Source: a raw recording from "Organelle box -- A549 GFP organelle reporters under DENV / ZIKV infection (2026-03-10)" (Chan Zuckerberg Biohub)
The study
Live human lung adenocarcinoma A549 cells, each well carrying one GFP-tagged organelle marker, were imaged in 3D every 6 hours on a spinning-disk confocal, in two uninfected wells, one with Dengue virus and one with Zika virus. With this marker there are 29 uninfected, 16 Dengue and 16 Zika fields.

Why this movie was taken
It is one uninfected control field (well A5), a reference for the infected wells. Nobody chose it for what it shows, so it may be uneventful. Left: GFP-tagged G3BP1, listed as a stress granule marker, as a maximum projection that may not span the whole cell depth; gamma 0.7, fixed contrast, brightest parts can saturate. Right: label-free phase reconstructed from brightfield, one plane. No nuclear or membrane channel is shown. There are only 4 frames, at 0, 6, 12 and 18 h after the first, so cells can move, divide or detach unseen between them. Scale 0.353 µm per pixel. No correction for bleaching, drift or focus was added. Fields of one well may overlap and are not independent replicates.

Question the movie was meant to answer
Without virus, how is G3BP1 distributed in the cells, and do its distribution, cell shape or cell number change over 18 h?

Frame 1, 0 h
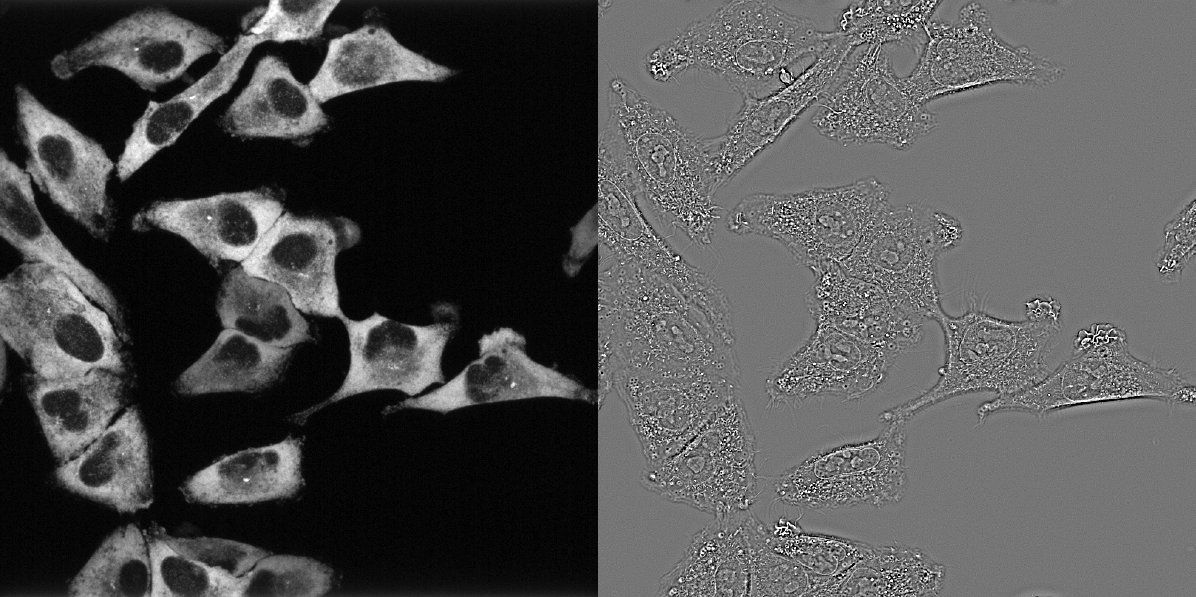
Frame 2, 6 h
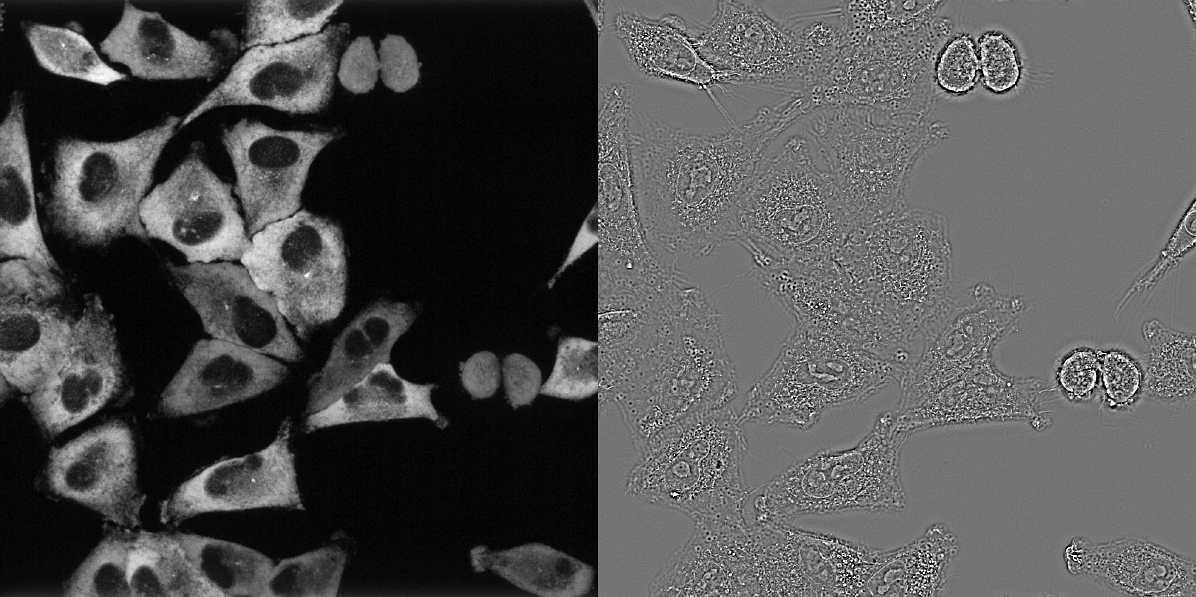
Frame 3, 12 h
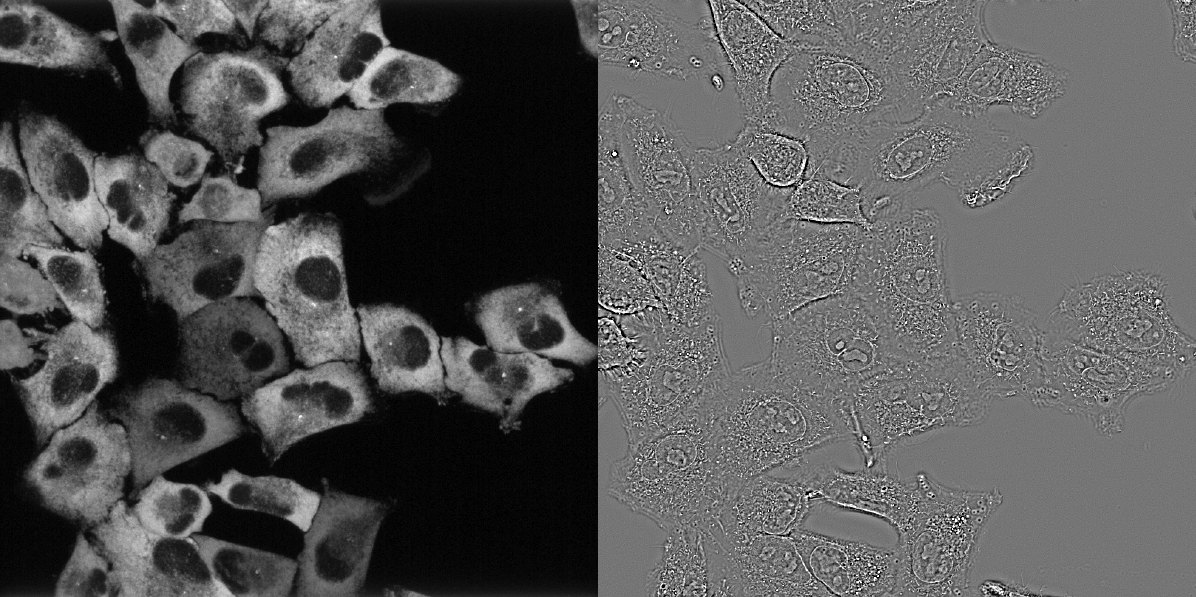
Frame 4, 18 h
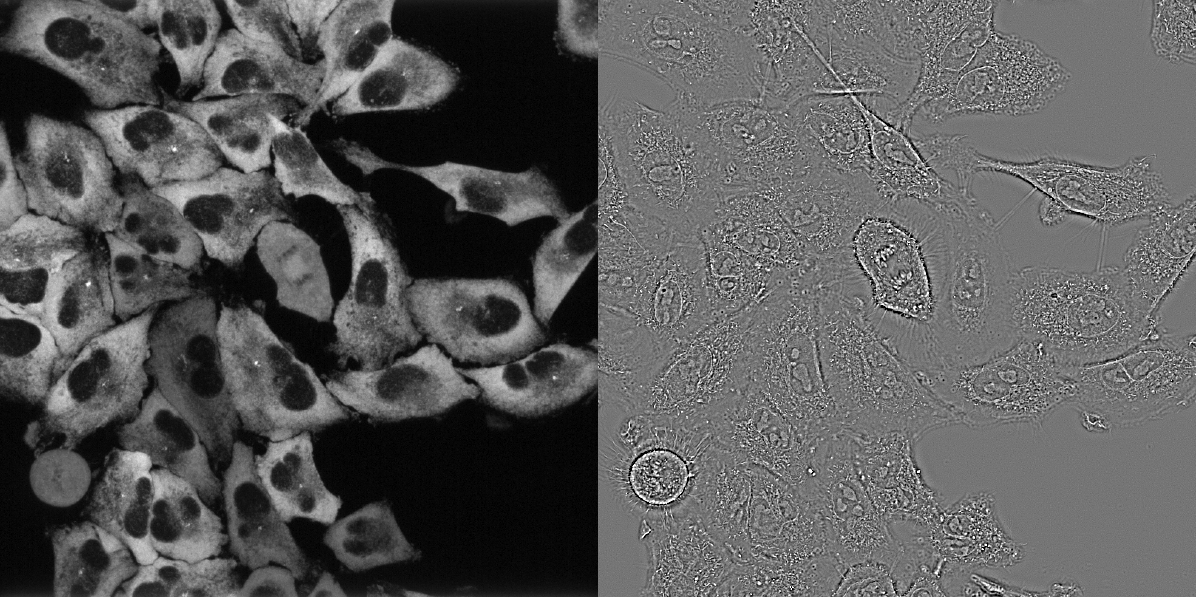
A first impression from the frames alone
Neighbouring cells with nuclei broken into several small bodies, possibly sisters of one faulty mitosis. Seen: at 18 h each of two adjacent cells has several separate small dark G3BP1-free bodies instead of one nucleus, and both have similar, lower-than-average G3BP1 signal. Nothing this fragmented was evident in this group at 12 h, when a dim cell with a single nucleus lay nearby. Inference: similar expression, contact and matching defects would fit two daughters of one division with chromosome missegregation, each rebuilding several micronuclei. This is more specific than the lobing already noted, because it would place the defect in one mitosis. Parentage was not seen, and large vacuoles could also exclude G3BP1.

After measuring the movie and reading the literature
Neighbouring cells with subdivided nuclei, parentage unknown
Two touching lung cancer cells in an uninfected culture each have a divided-up nucleus, which probably reflects ordinary division errors in this cell line, but pictures 6 hours apart cannot show whether they are sisters.

What cannot be shown comes first: there is no DNA label, no z-stack and no frame of the division, so parentage and cause are untested.

At 18 h two touching, moderately dim cells in this uninfected well do have subdivided nuclei (2 of 2), but less fragmented than described. The upper has one separate body (36 µm²) and a bilobed one (70 µm²) whose lobes stay joined. The lower has bodies of 42 and 17 µm²; a third dark patch is probably a gap at the cell edge. Most exclude G3BP1 as intact nuclei do, with phase outlines and nucleolus-like densities, and differ from the vacuoles in the Zika and Dengue movies. I take them as nuclear. GFP is a maximum projection, so a single lobed nucleus could look split, above all in the upper cell.

Are they sisters? Summed signals are 82 and 84. Two telophase pairs at 6 h are similarly matched, 66/64 and 45/48. A dim single-nucleus cell at 12 h carries 158, close to the sum. Against this, 5 of 66 pairings of outlined cells, this one included, match within 3%, while outlines alone shift sums by about 15%. A just-divided pair at 12 h (76 and 96) could equally be these cells, with the dim cell becoming the anaphase cell at 18 h (175). One tall cell, if correctly matched, lost over 40% of its signal between frames. Sisterhood is plausible (about 0.6); one faulty mitosis behind both is less so (about 0.4).

Is the pairing unusual? Nuclei with two or more separate bodies occur in 9 of 35 cells here, and in 11 of 35 and 6 of 17 in two other uninfected fields. At least one affected neighbour pair is expected by chance. On a loose score, including lobed nuclei (14 of 35), neighbours are affected as chance predicts (8 against 7.8). On the strict score all three fields show more affected pairs than expected (6, 7 and 4 against 3.1, 4.5 and 1.2; p = 0.07, 0.15, 0.02). This leans towards shared ancestry, but scoring was unblinded and post hoc. Such nuclei are visible in all five other movies.

The record has no paper. Labelled-DNA time-lapse in HeLa already followed micronucleated cells into daughters with many micronuclei (PMC2851613; also PMC7502055). What is left is an unproven instance of a known event. Minute-scale imaging with a DNA label would decide parentage.

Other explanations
1) Unrelated neighbours that each carry a common defect: about 0.4. For: prevalence of 9-14 of 35, and at least one affected neighbour pair is expected by chance in this frame (probability 0.98 strict). Against: matched size and brightness; strict-score clustering.
2) Sisters, but from the small post-mitotic pair at 12 h at (180,172) and (220,212), integrals 76 and 96, while the dim 12 h cell became the anaphase cell at (295,270), integral 175. About 0.3, included in the 0.6. Against: each of those cells shows one nucleus-like region at 12 h.
3) Vacuoles: about 0.1. Clear vacuoles in the Zika and Dengue movies have thick bright phase walls or foam-like packing, unlike most bodies here.
4) One lobed nucleus per cell, connected outside the projected depth: about 0.25 for the upper cell.
5) Projection: GFP is a maximum projection, so cytoplasm above or below a nuclear bridge could make one lobed nucleus look split, and cell thickness alters apparent dimness. The single phase plane supports separate outlines in the lower cell but does not exclude this in the upper one. Frame or display artefact: rejected, as GFP and phase agree in register.

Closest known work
Nearest, opened in passages: PMC2851613. Time-lapse of HeLa H2B-GFP under hydroxyurea: micronuclei form after mitosis from lagging chromatids or bridges, and micronucleated cells often give daughters with many micronuclei (Fig. 7B caption). Same: daughters with several nuclear bodies after a mitosis. Differs: DNA label, drug, HeLa, parentage followed. Left as new here: nothing in mechanism; only an unproven instance in untreated A549 G3BP1-GFP cells.
PMC7502055 (passages opened): micronuclei mostly persist in HeLa, and more form per mitosis in micronucleated cells, including without etoposide. Differs: tracked lineages.
PMC13325660 (passages opened): spontaneous multipolar mitosis and micronuclei in MCF10A and HeLa; no A549 passage returned.
PMC6505630 and PMC6051344 (not opened, abstracts only): chromosomes in micronuclei missegregate at the next division.

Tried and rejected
Automated dark-body segmentation also picked up gaps between cells, so it was used for sizes and ring levels, not counts. Integrated GFP was tried as a lineage tag: equal in 2 of 2 telophase pairs, but it does not single out a parent, and one tall cell, if correctly matched, fell from 479 to 272 between 12 and 18 h. The telophase control first merged the daughters and was redone. My first statement that neighbours are affected only as often as chance predicts held for the loose score alone and is withdrawn as a general claim.

